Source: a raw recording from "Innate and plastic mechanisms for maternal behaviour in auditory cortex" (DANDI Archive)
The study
The authors imaged calcium in excitatory or inhibitory neurons of the auditory cortex of female mice while playing pure tones, pup distress calls, and calls morphed to be faster or slower. Virgin females can learn to retrieve isolated pups while co-housed with a mother and litter.

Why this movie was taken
It is one of many recordings made to follow cortical responses across co-housing (before, at and after first retrieval). This virgin C57BL/6 female was tested for retrieval every 12 h and imaged 24 h after she first retrieved. Two-photon imaging in vivo of a calcium indicator (not named) in inhibitory neurons; a cell brightens as calcium rises with firing. One grey panel. Pup calls with changed inter-syllable intervals were played; the session label suggests morphs of prototypical call 61f (unsure). Sound times are not stored, so changes cannot be tied to a sound. The clip is raw frames 680-913 of 1200, about 0.26 s apart, 0 to 58.11 s; zero is not the recording start. A centred 7-frame (1.8 s) running mean and 1.3 px smoothing blur brief events; fine flickering grain is photon noise. Fixed contrast, enlarged 1.5-fold, no motion or bleaching correction; scale not recorded, orientation uncertain. Not chosen for its content; may be uneventful.

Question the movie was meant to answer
Do inhibitory neurons in auditory cortex change in calcium while tempo-morphed pup calls are played, and which cells, when and how strongly?

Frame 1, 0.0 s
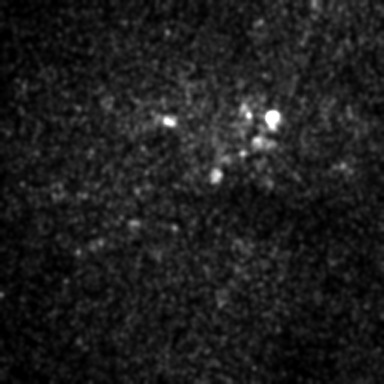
These are inhibitory interneurons of the auditory cortex in a living virgin female, a sparse minority among unlabelled excitatory cells. Sound-driven input from thalamus and neighbouring cortex makes them fire; spikes open voltage-gated calcium channels, calcium enters the cell body, and the indicator brightens, then fades as pumps clear the calcium and the indicator releases it. In mouse cortex that fading has a half-time from about 0.15 s to nearly 2 s, depending on the GCaMP6 variant, its delivery and the area (PMC4177405); the indicator here is not named. The GABA they release shapes how strongly and how precisely in time excitatory neurons follow sounds, so they are plausible regulators of tuning to the rhythm of pup calls. The experiment asks whether calls with altered inter-syllable intervals recruit these cells one day after this female first retrieved a pup.

At the start, indicator signal is concentrated in a few cells. One compact soma with a short extension, perhaps a proximal dendrite, is bright enough to saturate; a loose group of dimmer somata and small spots, probably processes, lies beside it, with a rounded cell and a separate elongated one further off. Most other labelled cells barely rise above photon noise, so they are probably near resting calcium or weakly labelled. One frame cannot separate firing from high indicator expression or a chronically calcium-loaded cell; only rises and decays from these baselines will show activity.

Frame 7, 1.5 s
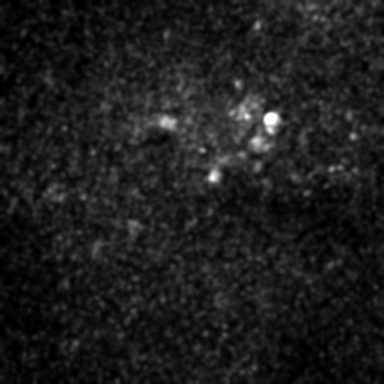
The brightest interneuron is already losing signal, and no cell shows a clear, lasting calcium rise. Its centre stays saturated, but the saturated core shrinks by about a quarter and the unsaturated rim dims by a similar fraction. The elongated cell's peak also falls by about 30% over 1.5 s. Both losses would fit pumps and exchangers clearing calcium after firing that ended before or near the clip's start. The rounded cell brightens slightly near 0.5 s and is back at its starting level by 1.5 s.

Tissue movement explains these losses at least as well. All the labelled cells slide together by about an eighth of the brightest soma's width, and the elongated cell broadens while its total signal drops much less than its peak. The neighbouring group of small spots becomes more diffuse, and an isolated small spot beyond it comes into view. The brain therefore probably moved in depth as well, carrying parts of these cells out of the thin optical section and others into it. A faint, beaded strand between the rounded cell and that group is probably a neurite, though which cell owns it is unclear. The early fades are therefore only weak evidence of earlier activity.

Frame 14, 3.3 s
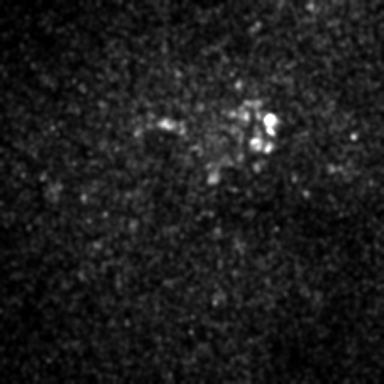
Tissue movement probably still dominates what these interneurons appear to do, with no clean calcium transient in any of them. Between about 1.8 and 2.6 s, the structures beside the brightest soma brighten and sharpen together. Its short extension becomes a distinct bright spot, and the blurred patch below resolves into two compact bodies. Over the same period the rounded cell dims and then levels off. The elongated cell narrows and brightens again into an arc bordering a dark patch, perhaps a vessel or unlabelled soma.

Firing would raise calcium inside a cell without redrawing its outline. Gains, losses and shape changes arriving together instead fit the brain settling at a slightly different depth, and the running mean also sharpens once movement stops. The elongated cell's recovery weakens the earlier idea that its fade was calcium clearance. Calcium entry in the paired bodies and clearance in the rounded cell remain possible, but cannot be separated from motion here.

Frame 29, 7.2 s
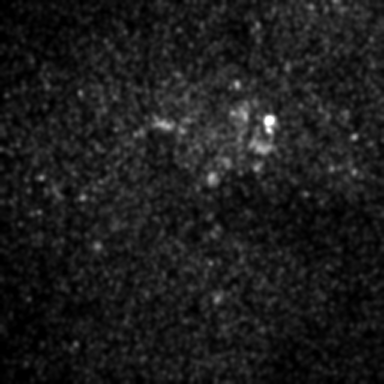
The interneurons still show no convincing firing-related calcium rise, and after a brief gain the main changes are losses. Beside the brightest soma, the paired body nearer the small-spot group brightens until about 4.1 s; both paired bodies then dim and merge by 6.7-7.2 s into a diffuse, curved patch, while the neighbouring small spots blur together. The short extension loses about 40% of its signal over the interval, and the brightest soma's saturated core keeps shrinking, by about a third. The elongated cell follows a different time course: its signal gathers into a compact spot by about 3.8 s, holds to about 5.5 s, then falls and spreads into a thin band.

Calcium clearance could lower the signal over these seconds, but should leave each cell's outline intact. The return of the diffuse patch seen before the earlier sharpening fits tissue drifting back through the optical section. The staggered timing leaves room for some real calcium decline, especially in the brightest soma, which stays round as it shrinks, or for a tilt that moves cells out of focus at different moments. The rounded cell changes only modestly, so there is no sign of shared recruitment.

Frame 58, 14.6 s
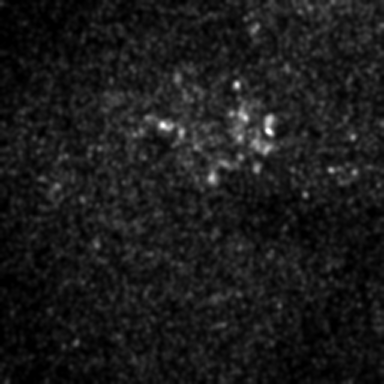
The brightest interneuron's loss of signal, until now a slow shrinking of its saturated core, becomes steep. The core recovers slightly by about 10 s, shrinks sharply between 11.0 and 11.5 s, holds for about 2 s, and by 14.6 s the soma is a dim, narrow body no brighter than its extension. Falling calcium after a period of firing is possible, since neighbouring small spots stay sharp rather than blurring with it, and the field as a whole barely moves sideways. If the extension is this cell's dendrite, its steady brightness argues against clearance, because thin dendrites usually clear calcium faster than somata; a slight tilt or depth shift would then fit better. Its ownership is uncertain, though: near 11.5 s it runs as one continuous curved band into a paired body below, so it may belong to that neighbour.

The elongated cell brightens by 8.4 s, stays compact to about 12.0 s, then weakens. This could be modest calcium entry, but it regains a form seen before 5.9 s, as expected if tissue moves back into focus. The rounded cell dips around 9.7-10.8 s and recovers by 13.3 s. These staggered changes show no shared recruitment of the interneurons.

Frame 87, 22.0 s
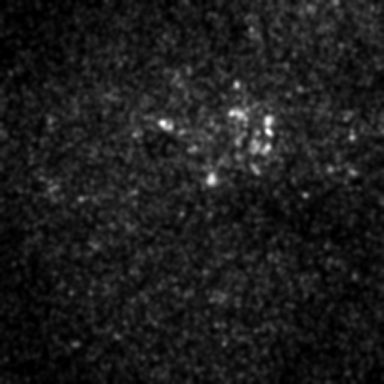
The rounded interneuron offers the best candidate so far for a real calcium increase, though a weak one. Its soma is dim at 15.9 s, brightens stepwise to about 20.7 s and is still bright at 22.0 s, while staying in nearly the same place. A single burst would normally raise calcium quickly and then decay, so a climb over about 5 s would need sustained or repeated firing. Against that, the beaded strand beside it has faded by the time the soma is brightest, as expected if a small depth shift centres the soma and loses the neurite.

The elongated cell broadens and dims at 15.9 s, peaks around 19.5-20.7 s, then shrinks to a compact spot. Meanwhile the previously brightest soma partly recovers beside its extension by about 19 s, and the paired bodies separate again by 22.0 s, as they did near 2.6 s. The soma's recovery could be renewed firing as easily as refocusing, so it does not settle what caused its earlier loss. Shared excitatory drive remains possible, but refocusing explains the changing outlines better.

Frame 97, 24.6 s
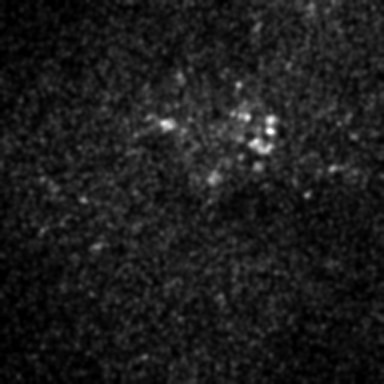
The rounded interneuron loses the signal it had gained. Its soma stays bright to about 22.8 s, then fades through 23.3-24.1 s and is a dim, broadened patch by 24.6 s. A fall over roughly 2 s could be calcium clearance after firing stops, but clearance should not spread the soma's outline. This weakens the earlier case for a real calcium rise and suggests the cell drifted into and then out of focus.

Nearby structures change shape at the same time and, from about 23.8 s, slide together in a common direction. The paired bodies join by 23.3 s into a bright U-shaped band, as the half nearer the small-spot group gains about 80% while the other half changes little. They may be parts of one soma's cytoplasm curving around a nucleus that excludes the indicator, now cut at another depth, but their unequal change also suits two separate structures. The previously brightest soma dims near 23.3 s and partly returns as a rounder spot, while its extension stays bright. The elongated cell gains a faint side process, probably a neurite entering focus. No shared, soma-wide calcium rise emerges from these opposing changes.

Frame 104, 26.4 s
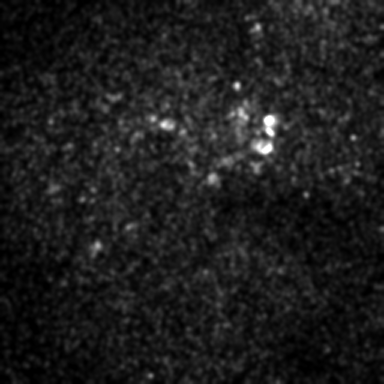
The brightest interneuron and the U-shaped structure beside it both gain signal, but not in step, which weakens the case for joint calcium entry. The bright soma began recovering near 23.5 s and grows steadily to an apparently saturated spot by about 25.6-26.4 s; a ramp of about 3 s is longer than averaging alone would make from one abrupt rise. The U changes later and only in part: between about 25.3 and 25.9 s the half nearer the extension gains about 40%, while the half nearer the small-spot group stays level. If the U were one soma around an indicator-poor nucleus, firing should raise both halves.

The whole field has meanwhile slid part of the way back toward where it lay at the start, when the bright soma was brightest, and a short distant process appears as the U brightens. Tissue returning to an earlier depth would explain this, though the movement does not exclude some real calcium entry. The rounded interneuron stays dim while its outline tightens, and the strand beside it reappears, now reaching toward the U. The elongated cell changes little, so any true activation was not shared by all labelled cells.

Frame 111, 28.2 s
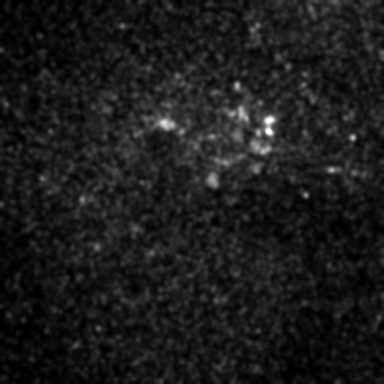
The U-shaped structure and the brightest soma beside it both lose signal, on different time courses. The U's rim stays bright to about 27.1 s, then loses about half its signal within half a second and stays dim. Its bright spell lasts about 1.8 s, the width of the running mean, so the underlying event was probably under a second long. So steep an end after averaging would need a calcium signal that halves within about 0.2 s, faster than is typical of virally delivered GCaMP6 in mouse cortex (PMC4177405), though within reach of the fastest lines. The bright soma fades more gradually, losing about a third of its signal between 26.9 and 28.2 s, as calcium clearance could produce.

Movement still competes with activity in both. The field slides back as they fade. As the U dims, a small spot appears between it and the bright soma's extension, the nearby strand thins and loses its link toward the U, and a distant short process emerges among faint horizontal streaks, suggesting a sudden jolt that the running mean then carries across several frames. The extension remains bright, and the rounded and elongated cells change little, so there is again no population-wide recruitment.

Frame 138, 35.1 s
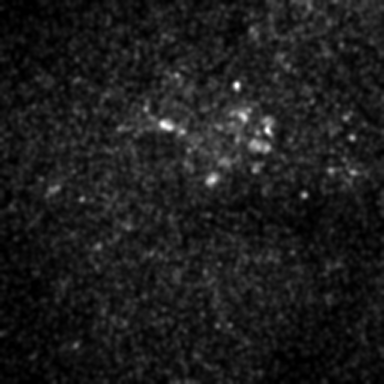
The rounded interneuron brightens and holds its level, which leaves modest, sustained calcium entry possible but unproven. Its soma is dim at 28.2 s, brighter by 30.5 s and remains so to 35.1 s, without the quick rise and decay expected of one burst. Its outline also changes from nearly triangular to round to a slanted oval, so refocusing probably contributes. At 30.5 s the strand appears to join this soma, suggesting that it is one of its dendrites. Soma and strand are bright together there, so the earlier idea that depth shifts simply exchange one for the other does not always hold.

The brightest soma keeps losing signal until about 30 s and then stays low. Its extension stays bright until about 33.5 s, then thins and loses about 40% of its signal by 35.1 s, just as the isolated small spot beyond the small-spot group doubles in brightness. Calcium falling in one neurite and rising in another could do this, but opposite changes at one moment also suit a depth shift. The U resolves into paired bodies near 29.7 s, and one later looks like a dim-centred ring, so it may be a cell of its own. The elongated cell broadens, then narrows and brightens by 35.1 s, with faint processes leaving its soma. No shared recruitment is evident.

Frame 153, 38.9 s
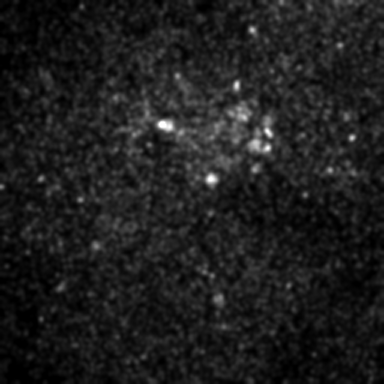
Several interneurons gain signal within about 1.5 s, the broadest joint increase so far, but a depth shift accounts for more of it than shared firing does. The rounded interneuron first dims and narrows to a wedge by 36.9 s, ending the sustained level noted earlier, then returns as a compact, bright, round soma by 38.4 s. The elongated cell becomes brighter and fuller from 37.6 s. One of the paired bodies brightens around then too, and later the other becomes a sharper spot.

Shared excitatory drive could raise calcium in these cells together, and the averaging would hide whether the rises were abrupt. Yet the strand that reached the rounded soma at 36.9 s fades as that soma rounds up, while the neighbouring group of small spots becomes diffuse. A faint rounded body, probably another soma, also appears far from the main group. Tissue moving through the optical section would produce all of these exchanges, although some added calcium entry remains possible.

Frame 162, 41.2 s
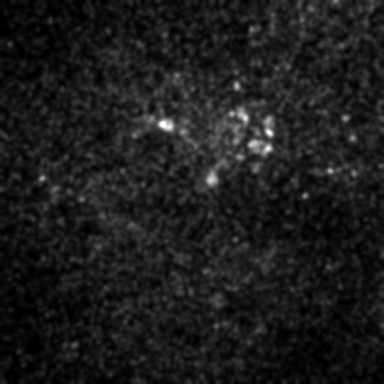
The joint gain in these interneurons reverses only in part, and the cells do not reverse together. The rounded interneuron peaks near 39.2 s, loses about a fifth of its signal by 39.9 s and then holds that level to 41.2 s, a step that calcium clearance could also produce. The strand beside it re-forms about a second later, and by 41.0-41.2 s it runs as a beaded process from this soma toward the paired bodies. Clearance alone would not bring a dendrite into view, and the contact strengthens the idea that the strand belongs to this cell.

The paired body nearer the extension gives the interval's clearest rise, brightening by about a third to a peak near 40.2 s and then fading; it could be calcium entry. Its partner dims as it brightens and recovers as it fades, and firing of one shared soma would not produce that exchange, so either the bodies are separate or tissue is moving through focus. The elongated cell peaks near 39.9 s and dips slightly by 41.0 s. The neighbouring group sharpens from a diffuse patch into distinct spots by about 40.4 s, while the faint distant soma nearly disappears. These changes still favour a depth shift over shared firing.

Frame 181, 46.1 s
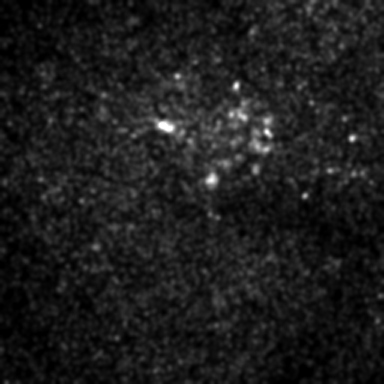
The elongated interneuron gives its clearest candidate for a calcium transient so far. Its soma fills out from 41.2 s into a saturated oval by 42.8 s, holds through 43.5 s, then shrinks to a narrow body by 44.5 s. The rise and fall are nearly symmetrical and the peak is little wider than the running mean, so the underlying event was probably shorter, about a second. The paired bodies do not brighten with it, so shared drive is not needed. An isolated spot some distance from this soma more than doubles with it and falls again by about 44.5 s; it could be one of the cell's own processes sharing its calcium, or another structure crossing focus with it.

Refocusing still competes. During the rise, a faint process slants from this soma toward the rounded cell; it then fades, and as the soma shrinks, a curved process on the opposite side becomes distinct. Different neurites entering the optical section suggest a tilt or depth change, and the soma's partial recovery by 46.1 s fits either renewed calcium entry or refocusing.

The rounded interneuron is brighter by 42.0 s, dips near 43.5 s, then is compact and bright at 44.5-45.3 s as its strand fades, repeating the earlier soma-strand exchange. Its timing differs from the elongated cell's, so no common recruitment is evident.

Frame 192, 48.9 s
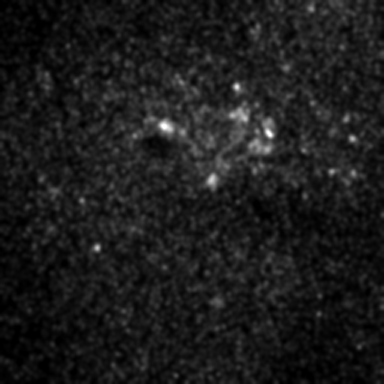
The elongated interneuron completes a second rise as strong as its last, then loses signal together with the rounded one. Its soma is a full, saturated oval by 46.6-47.6 s and dims through 48.1-48.9 s. A second burst is possible, and two peaks about 4 s apart make this cell the strongest candidate so far, but the isolated spot that rose with it before gains only briefly here. The rounded cell is bright to about 47.6 s and fades with it.

Shared calcium clearance could explain the joint loss, but the whole field begins to slide as it happens, and the outlines change. As the rounded soma fades and narrows, its strand resolves into two thin branches that converge near it, one heading toward the group of small spots and the other toward the paired bodies. Falling calcium would dim these processes rather than reveal them, and the branching strengthens the case that they are this cell's dendrites. The elongated soma becomes smaller and rounder, while faint processes on either side and the adjacent dark patch, still perhaps a vessel or unlabelled soma, become distinct. A small distant spot brightens as another near the rounded cell fades. The extension gains signal and the paired bodies dim slightly, so no shared recruitment is evident.

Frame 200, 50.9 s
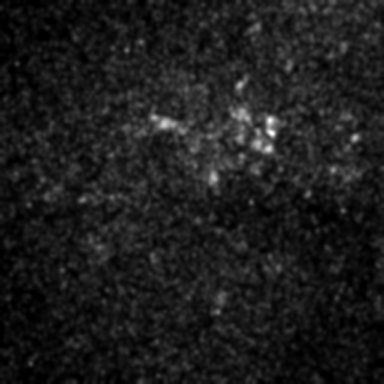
The previously brightest interneuron and its paired-body neighbours gain signal as the elongated cell loses it, but the tissue appears to be changing depth rather than switching activity between cells. The whole field slides sideways, its largest movement since the opening seconds, and moves again toward the side where the bright soma was strongest before. That soma, faint at 48.9 s, returns gradually from about 49.7 s as a distinct body beside its persistent extension, and the paired bodies sharpen. Modest calcium entry in these neighbours is possible. Meanwhile the elongated cell fades and by 50.7-50.9 s flattens into a narrow band, a change of shape that calcium clearance would not cause. The dark patch beside it also fills in, pointing to a different optical section.

The rounded interneuron's two branches disappear by about 49.7 s while its soma dims and narrows; the soma then recovers slightly without them. Here soma and dendrites fade together, so clearance could contribute, but a distant spot blurs over the same period and another near the small-spot group lengthens into a short process. No shared recruitment is evident.

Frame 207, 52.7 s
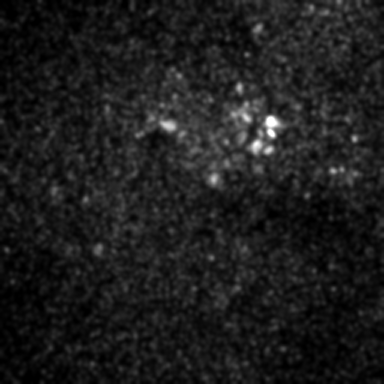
The brightest interneuron continues to gain signal, now joined by one of the paired bodies beside it, a possible sign of shared calcium entry, although refocusing again fits more of the changes. The bright soma climbs steadily from about 50 s, reaching saturation by about 51.7 s and its highest level near 52.5 s, while its extension also brightens by about a third. The paired bodies separate clearly after 51.5 s, and the one nearer the small-spot group gains about 40% by 52.2 s while its partner stays level. The half that brightened near 26 s was the other one, so the pair does not behave as one soma repeatedly driven with its neighbour. A burst could drive the later part of this rise, and the signal has not decayed by 52.7 s.

Elsewhere the tissue appears to change depth at the same moment, with the field still displaced toward the side where the bright soma was strongest before. The elongated cell shortens from a band to a compact oval as the dark patch beside it reopens, the small-spot group sharpens, and a faint distant soma fades while another spot becomes compact. The rounded interneuron grows rounder with only a slight, passing gain. Firing would not redraw so many outlines together, so population-wide recruitment remains unsupported.

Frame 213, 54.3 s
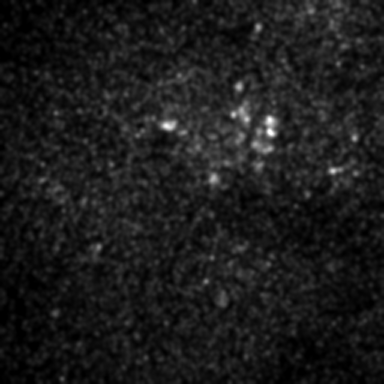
The brightest interneuron and one paired body lose the signal they had gained, the body abruptly and the soma more slowly. The body nearer the small-spot group falls by about 40% between 53.0 and 53.8 s. Its bright spell lasted about 1.8 s, the width of the running mean, so the event behind it was probably under a second long. The pair then joins into a faint curved band. The bright soma shrinks over about 1.5 s and by 54.3 s is a narrow body about as bright as its extension. Its fall is a better candidate for calcium clearance than most, because the field stays displaced to the same side while the soma fades and its extension stays bright. Near 26 s the other paired body brightened instead, so repeated common drive to this soma and one neighbour is not supported.

Changing depth is still suggested elsewhere: a faint rounded body, probably a soma, emerges far from the group from about 53.5 s while another distant one blurs, and a thin process appears beyond the elongated cell. That cell keeps nearly the same signal as it becomes crescent-shaped, and the rounded interneuron barely changes, so no recruitment is shared across the labelled cells.

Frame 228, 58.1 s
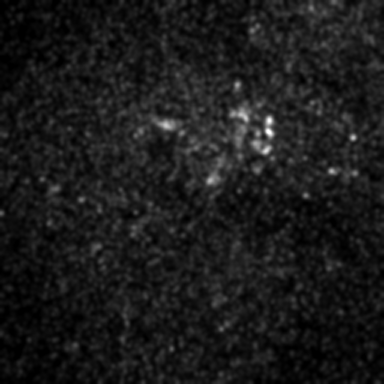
The rounded interneuron shows a modest, transient gain that could be calcium entry. Its soma becomes brighter and rounder from about 55.6 s, stays so to 56.8 s, then fades to a small, slanted body by 58.1 s. A beaded strand beside it appears as the soma brightens, so this is not the usual soma-strand exchange, and firing could raise calcium in both. However, as the soma fades, a different process aimed at the small-spot group replaces that strand, which fits tissue shifting through the optical section.

The elongated cell thins into a faint slanted band by 56.3 s, just as the rounded cell brightens, then partly recovers. The faint distant soma vanishes by then, and the small spots regroup into a hooked band. The brightest soma and its extension persist as two narrow spots, while one paired body sharpens. The clip ends without a convincing shared transient, leaving recruitment by pup calls unresolved rather than excluded.

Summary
Sound-driven input makes auditory cortical inhibitory interneurons fire. Spikes admit calcium, the indicator brightens, and pumps then restore baseline. The GABA these cells release shapes when excitatory neurons respond.

Here a few labelled cells fluctuated without a clear shared transient. The brightest soma lost signal from the start, its saturated core halving within about 6 s, and was dim by 14.6 s; it returned most strongly near 25-28 s and 51-54 s. Brief gains in the neighbouring paired bodies fell inside both episodes, but in a different body each time (25.6-27.4 and 51.7-53.5 s). The rounded cell was brightest in the first 1.5 s and gained signal again near 20-22, 39, 42 and 44.5-47.6 s, with smaller gains at 30.5-35.1 and 55.6-57 s. The elongated cell peaked twice, at 42.8-43.5 and 46.6-47.6 s.

Most changes also redrew somata or swapped them for neurites, which fits tissue moving through the optical section. Small spots missing at 0.0 s come into view within about 3 s, as the whole field slides and settles. The field slid partly back near 24-26 s and again after 49 s, each time as the brightest soma returned; the rounded and elongated cells tended to be brighter when it lay the other way. Sideways position alone accounts for about half the variation in each of these three cells. Axial brain shifts of several microns do occur in head-fixed mice and change the signal from small structures (PMC7318612).

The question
The movie does not answer whether morphed calls change interneuron calcium, because sound times are missing. It answers only weakly which cells may have been active. The best candidates are the elongated cell (41.2-44.5 and 45.6-48.6 s) and the brightest soma, whose fall at 53-54.5 s came without a matching slide of the field. The paired-body gains (25.6-27.4 and 51.7-53.5 s) and the rounded cell's gain at 55.6-57 s are weaker: each lasted about as long as the averaging window. All coincided with refocusing nearby, so none is a secure transient. Strength cannot be measured, given saturation, averaging and uncorrected motion. No population-wide recruitment is visible, but brief, weak or out-of-plane responses are not excluded. Such activity can be seen by this method: in another female of the dataset, several interneurons brighten severalfold, some together, while the field holds still.

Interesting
1. The brightest soma is strong when the field lies to one side, and the rounded and elongated cells when it lies to the other. A tilt in focus is the likeliest cause. If the animal was awake, body movement or arousal could instead shift the brain and change the firing of different interneurons in opposite directions. Confidence in the association is moderate, in any activity behind it low. Volumetric imaging with a calcium-insensitive reference dye and tracking of movement would separate these.

2. The rounded cell appears to send branched, beaded processes toward the small-spot group and the paired bodies, clearest at 48.9 s. Smooth or sparsely spiny interneuron dendrites are often beaded, so these are probably dendrites, perhaps near neighbours that supply input. I am moderately confident the processes belong to this cell, but have no evidence of synapses. A z-stack with single-cell filling and synaptic labelling would test this.

3. A dark patch beside the elongated cell opens and closes, clear at 48.9 s and filled by 50.9 s. It could be a vessel that changes calibre, although refocusing is likelier. Confidence is low; a vascular dye with tracking of depth and animal movement would decide.

